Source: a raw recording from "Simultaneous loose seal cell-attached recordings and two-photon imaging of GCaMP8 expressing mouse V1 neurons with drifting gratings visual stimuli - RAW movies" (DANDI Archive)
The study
JGCaMP8 calcium sensors were delivered by AAV (synapsin promoter) to layer 2/3 of mouse primary visual cortex. Two-photon imaging was combined with loose-seal recording of one neuron's action potentials, to test how quickly and reliably fluorescence reports spikes.

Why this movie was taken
It is one of many recordings, collected across sensors and cells to compare fluorescence with spikes; it was not chosen for what it shows. Lightly anaesthetized male mouse 478411, about 117 µm deep; cell bodies and neuropil express jGCaMP8f, brighter as calcium rises. Top panel: fluorescence. Bottom panel: dF/F of the same field against each pixel's 25th percentile in this clip, -9.7% (black) to +39.7% (white), dim pixels damped. The pipette-recorded neuron, a putative pyramidal cell, lies about 46% from the left and 51% from the top of each panel. Pixels are 0.42 µm. Acquired at 122 Hz, 20 raw frames averaged per frame (about 0.16 s), so faster changes are blurred; 201 frames, 0-32.8 s, the last part of a longer recording. Smoothed; no motion or bleaching correction. Full-field gratings (1 Hz), shown to the opposite eye: 90° 0.0-0.8 s, 315° 2.9-4.8, 135° 6.9-8.9, 90° 10.9-12.9, 180° 14.9-16.9, 270° 18.9-20.9, 315° 22.9-24.9 and 26.9-28.9, 360° 30.9-32.8.

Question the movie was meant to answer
Does fluorescence in the recorded neuron, other cells or neuropil change during the clip, and how does it relate to the gratings and to the recorded neuron's spiking?

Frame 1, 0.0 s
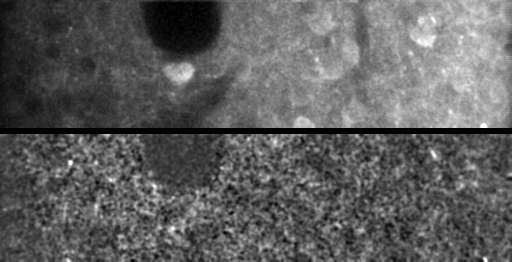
Layer 2/3 of visual cortex is a dense mesh of axons and dendrites (the neuropil) around scattered neuron bodies. When a neuron spikes, voltage-gated channels admit calcium, which binds jGCaMP8f and brightens it; pumps and buffers then clear the calcium, so in other work the signal after a single spike fades within a few hundred milliseconds at most. Many mouse V1 neurons prefer particular orientations or directions, so the changing gratings should recruit different cells. The loose-seal pipette detects one neuron's spikes directly, testing how faithfully its fluorescence reports them.

Here several somata stand out from the glowing neuropil: one beside the large dark profile, probably a blood vessel lumen without sensor, and others deeper in the brighter tissue. Their resting brightness mixes calcium with sensor expression, so it does not prove activity. The recorded neuron is a pale ring that barely separates from neuropil, at the end of an oblique dark band that is probably the pipette's shadow.

A 90° grating is already running, and the neuropil stands about 6-11% above its low level for the clip, so many axons and dendrites probably carry visually driven calcium. No soma stands clear of this haze. A few bright specks could be active processes. The recorded neuron is no higher than its surroundings, and its pipette detected no spikes in this clip.

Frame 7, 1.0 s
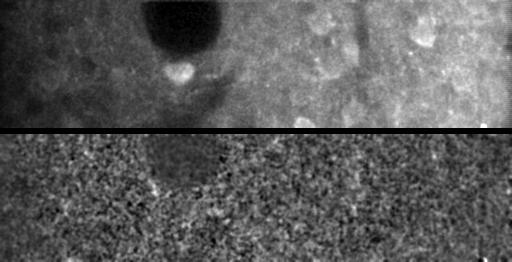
The neuropil stays raised, about 5-10% above baseline, until the 90° grating ends at 0.8 s, then begins to fall as the screen enters the gap, as expected if visual input was driving many axons and dendrites together. Against this, the pale neuron beside the thin dark vertical band, probably a small vessel, gives a brief response of its own. Its edge brightens in dF/F at 0.7 s, a faint patch roughly filling the soma follows at 0.8 s, about 10% above the surrounding neuropil, and by 1.0 s it has largely faded. That course suits calcium entering during one or a few spikes late in the grating and then being cleared, with jGCaMP8f releasing it quickly. The rise is weak and began along the vessel border, so a small tissue shift is not excluded, although the field holds still to well under a micrometre. One event cannot show tuning.

A thin streak below the large vessel at 0.2 s lasts one frame, as the vessel rim darkens, so it is probably movement. The recorded neuron brightens only as much as the neuropil around it, and its pipette detects no spikes, so that change is probably light from neighbouring processes.

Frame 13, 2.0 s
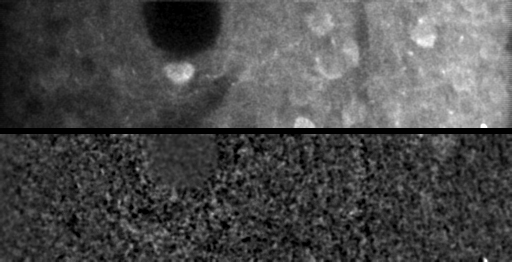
With the grating gone, the neuropil gives up its calcium: its signal falls from 5-7% above baseline at 1.0 s to about baseline by 2.0 s, as visually driven input to its axons and dendrites is withdrawn. Two small sites become active during this fall, so they look spontaneous, although either could be a late response to grating offset. At 1.1 s a short, upright process near the edge of the field, beyond the thin vertical vessel, flashes with a roughly soma-sized halo. Only a faint patch remains at 1.3 s, and by 1.5 s it is gone. The process is visible at rest, so this is probably calcium entering a dendrite, with the halo coming from its partly out-of-focus soma or nearby neuropil.

A second patch, just beyond the far bright soma, appears at 1.1 s, strengthens at 1.3 s, dips at 1.5 s, then peaks around a bright core at 1.6 s and is nearly gone by 2.0 s. The dip and return suggest at least two spike groups, with jGCaMP8f shedding calcium between them. Both rises are local and stronger than the earlier response of the neuron beside the thin vessel, which does not recur.

The recorded neuron fades with its surroundings and fires no detected spikes.

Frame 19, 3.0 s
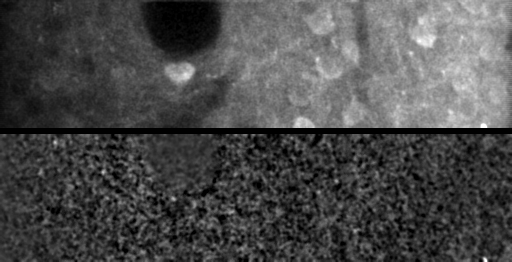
The network settles back to its calcium baseline and stays quiet through the rest of the gap between gratings. The patch just beyond the far bright soma leaves a faint remnant at 2.0-2.1 s that is lost in the noise by 2.3 s, roughly 0.7 s after its peak. That is slower than expected after one spike with this fast sensor, so the source probably fired a few more spikes, or its calcium was cleared slowly after a burst. A very faint lightening at about the same place at 2.8 s is gone by 3.0 s and is too weak to call a second event.

The recorded neuron again shows no soma-wide rise, and the neuropil does not brighten together. The 315° grating has only just appeared, at 2.9 s. Visual signals typically take several tens of milliseconds to reach mouse V1, and calcium must then build up, so the lack of a response at 3.0 s says nothing yet about these cells' preference for this grating.

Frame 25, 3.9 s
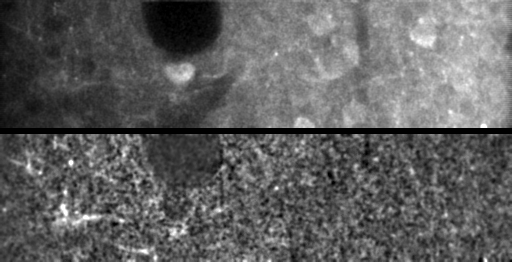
Axons and dendrites across the field take in calcium together as the 315° grating drives the network. The neuropil starts to climb about 0.2 s after onset and by 3.9 s stands about 6% above baseline in the brighter tissue and about twice that in the dimmer tissue. Within this rise, fine branches in the dim neuropil across the large vessel from most somata are faint in dF/F at 3.6 s, stand out by 3.8 s and remain at 3.9 s, when another branch joins them. They rise more than a quarter above rest, well beyond the neuropil around them. The signal keeps to connected branches while somata and vessels hold their outlines, so calcium entering a dendrite or axon is likelier than tissue movement, though a slight change in depth cannot be excluded.

A spot on the large vessel's flank, bright from 3.4 to 3.8 s, may be another active process. A soma at the field's edge between the two vessels also rises from 3.3 s, only about 6% above its surroundings, so it is a weak candidate response. One presentation cannot show tuning.

The recorded neuron brightens by about 5%, no more than nearby neuropil, and its pipette detects no spike, so this is probably light from surrounding processes.

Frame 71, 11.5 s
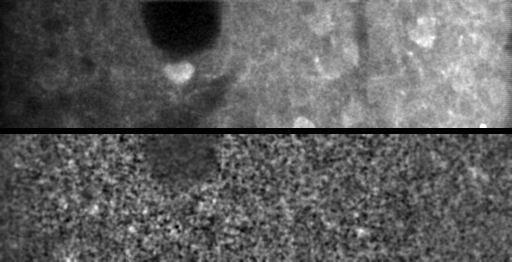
The network follows the stimulus again: the neuropil empties between gratings, rises by about 6-11% during 135°, falls after it, and is rising once more at 11.5 s, 0.6 s into the 90° grating. The branches in the dim neuropil across the large vessel respond to 135° as they did to 315°: strong at 7.5 s, nearly absent at 8.0 s, strong around a bright node at 8.5 s, and mostly gone by 9.5 s. A small spot beyond the recorded neuron, seen in both gratings, peaks at 7.7 and 8.7 s. Peaks about 1 s apart fit these processes following the 1 Hz grating cycle. The two gratings share an orientation but move oppositely, and at 11.5 s, with 90°, both are quiet, so these neurites are probably orientation-tuned. A site below the bright vessel-side soma is raised from 7.2 to 9.3 s, more steadily.

Activity also follows the end of 135°. The upright process flashes at 9.0-9.2 s, and from about 9.3 to 10.8 s small puncta scattered widely across the field brighten together. They are probably boutons of one axon, or of co-active axons, firing after offset. Patches of soma size flash at 9.8 s.

The recorded neuron rises and falls with its neuropil and fires no detected spikes.

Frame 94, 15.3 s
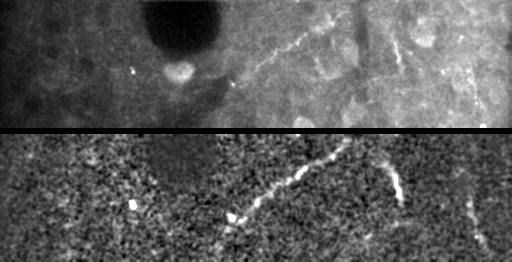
The 180° grating has been on for about 0.4 s, and several neurites now carry strong calcium signals. A long beaded process brightens along its visible length, passing close to the recorded neuron toward the thin vertical vessel. Others light up beyond that vessel, with a compact spot across the large one. All were dark at 14.6 s and the first beads appear at 15.1 s, while vessel and soma outlines barely change, so calcium entry is likelier than movement. Spikes in out-of-plane neurons probably invaded these axons or dendrites, though a local dendritic spike could also light a whole branch. The timing suits a visual response, but one presentation cannot establish tuning. The pipette detects no spikes, so the process beside the recorded soma is not reporting that cell's firing.

Earlier, during 90°, the neuron beside the thin vessel fires clearly: its soma fills at 11.8 s, about 20% above its surroundings, and again at 13.0 s, just after offset. It also brightened late in the first 90° grating, so it may respond to this direction. Weaker, branching processes appeared at 12.8 s and were gone by 13.0 s.

The neuropil, raised through the 90° grating, empties in the gap and climbs again by 15.3 s, as expected of diffuse visual drive.

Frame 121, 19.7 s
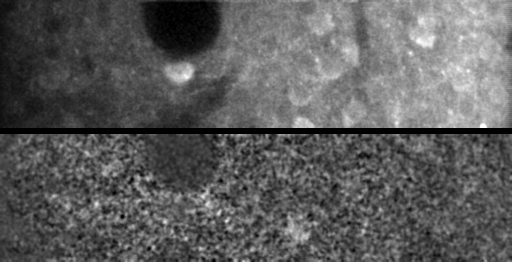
Two somata take in calcium soon after the 270° grating begins. The neuron beside the thin vessel fills first, at 19.3 s, about 20% above its surroundings, and has largely faded by 19.7 s; it also fired during 90°, the opposite direction of the same orientation. A soma near the recorded neuron, on the side away from the large vessel, barely stood out at 19.0 s, but by 19.7 s its body is visible in fluorescence and a diffuse dF/F patch fills it. Neighbouring somata and vessels keep their outlines, so spiking is likelier than a shift in depth, though one presentation cannot show tuning.

The neurites active at 15.3 s lost their dF/F signal by 16.1 s, with the 180° grating still running, so they probably carried a brief burst. A spot at the field's edge near the thin vessel instead flashes twice, at 15.7 and more strongly at 16.6 s, about one grating cycle apart. In the gap, at 18.4 s, a chain of puncta in the dim neuropil fires without a grating.

The neuropil peaks about 0.5 s into 180°, is low by 16.7 s, before that grating ends, stays low through the gap, and rises again by 19.7 s with the new drive. The recorded neuron shows only its neuropil's change and no detected spikes.

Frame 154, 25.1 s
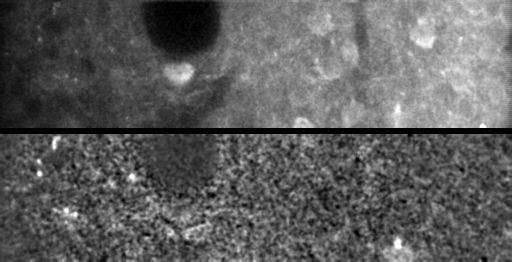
A soma at the field's edge between the large and thin vertical vessels responds strongly early in the 315° grating. It is dark at 23.1 s, fills by 23.3 s and holds about 25-30% above its surroundings until 24.4 s, then weakens and is nearly gone at 25.1 s. jGCaMP8f sheds calcium quickly, so this plateau probably means repeated spikes, with firing falling before offset. The same soma rose weakly, about 6%, in the first 315° grating and not in the other directions so far, so it is probably direction-tuned. The branches across the large vessel also respond, though less than before, in keeping with a 315°/135° orientation preference.

The soma near the recorded neuron reached its own peak at 20.7 s, late in the 270° grating, and faded over the following gap. The neuron beside the thin vessel fires again at 20.2 and at 23.3 s.

Offsets also drive activity. The upright process, with its soma-sized halo, fires weakly at 21.1 s and strongly at 25.1 s, each about 0.2 s after a grating ended, as it did at 1.1 and 9.2 s. Puncta scattered across the field brighten together at about 21.0-21.8 s. This pattern favours an offset response over spontaneous firing.

The recorded neuron follows its neuropil and fires no detected spikes.

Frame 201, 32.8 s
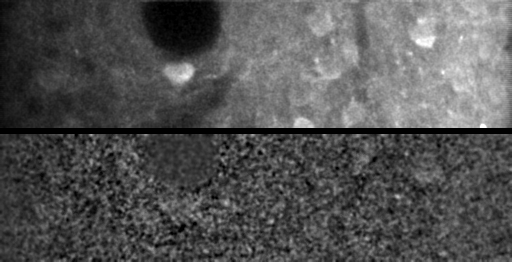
The edge soma between the vessels answers 315° again: it fills at 27.4 s, about 20% above its surroundings, and returns at 28.4 s, roughly one grating cycle later. It has now risen in all three 315° gratings, so its direction preference is well supported, although the size varies. The branches across the large vessel are active from about 27.5 to 28.9 s, supporting their 315°/135° orientation preference.

After each of the two 315° gratings the scattered puncta brighten together, at about 25.2-26.6 and 29.5-30.2 s, again as if one axon or a co-active group fired when the grating stopped.

The 360° grating then evokes the largest neuropil response of the clip. It rises across most of the field by 31.3 s (about 0.4 s after onset), peaks at 31.6-31.8 s about 11% above baseline, and is nearly gone by 32.5 s while the grating still runs. The vessel and soma outlines hold, so many axons and dendrites were probably driven together and then adapted, though a brain-state change remains possible. Near the peak, a compact structure between the two vessels, smaller than most somata, flashes and has mostly faded by 32.3 s, probably a brief burst. The edge spot that flashed during 180° flashes again at 31.3-31.6 s.

The recorded neuron rises only with its neuropil. Its pipette detects no spikes, so that rise is not its own firing.

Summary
In layer 2/3 of visual cortex, spikes admit calcium, which brightens jGCaMP8f in somata, dendrites and axons until it is cleared. Here the neuropil acts as a shared visual signal: it rises by roughly 4-12% in every grating and falls in every gap, as in other work where layer 2/3 neuropil answered gratings more reliably than single cells (PMC5519560). Sparse local events ride on it. An edge soma between the vessels rises in all three 315° gratings (weakly at 3.3, strongly at 23.3-24.4, again at 27.4 s). The neuron beside the thin vessel fires near 0.8, 11.8, 13.0, 19.3, 20.2 and 23.3 s, and a soma near the recorded cell from 19.7 to 21 s, peaking at 20.7 s. Beaded neurites fire once, at 15.3 s. Branches across the large vessel respond mainly to 315° and 135°. An upright process and a set of scattered puncta fire after several gratings end.

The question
Yes for neuropil and other cells: neuropil follows every grating, and some somata and neurites respond repeatedly to particular gratings. The best tuned soma prefers 315°; few repeats limit this. The recorded neuron fired no detected spikes. Its fluorescence changes by a few percent, tracking the surrounding neuropil (correlation about 0.86) and never rising clearly above it, so silence matches the lack of a separate transient and the shared change is probably neuropil light. With no spikes, sensitivity to spikes cannot be measured here. In another neuron of the study, a train of 33 spikes raised the soma more than 100% above its surroundings; a single spike in another cell of this mouse did not stand clear of noise at this averaging.

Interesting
1. Orientation tuning appears in fine processes as well as a soma. Branches across the large vessel and a small spot beyond the recorded neuron respond in all four 315°/135° gratings, and a spot at the field's edge only in 180° and 360°. Some peaks come 1 s apart, fitting the grating cycle. Confidence is moderate, since the sites were found in the same clip and slight depth shifts are possible. More randomized repeats with a calcium-insensitive reference dye would test it.

2. Scattered puncta brighten together after gratings stop, clearly in four of eight gaps (after 135°, 270° and two 315°), and the upright process fires within about 0.3 s of four offsets. The puncta could be boutons of one axon carrying an OFF or rebound signal. Confidence is good that they fire together, low to moderate about offset as the cause, since other offsets failed. Varying grating duration and final phase, and tracing the axon, would separate the options.

3. The neuropil response fades early during 180° and 360° but is sustained during 90° and 270°. This could reflect adaptation, recruited inhibition, luminance phase or brain state. Confidence is good in the time courses, low about the cause. Longer repeated gratings with EEG and pupil recording would test it.

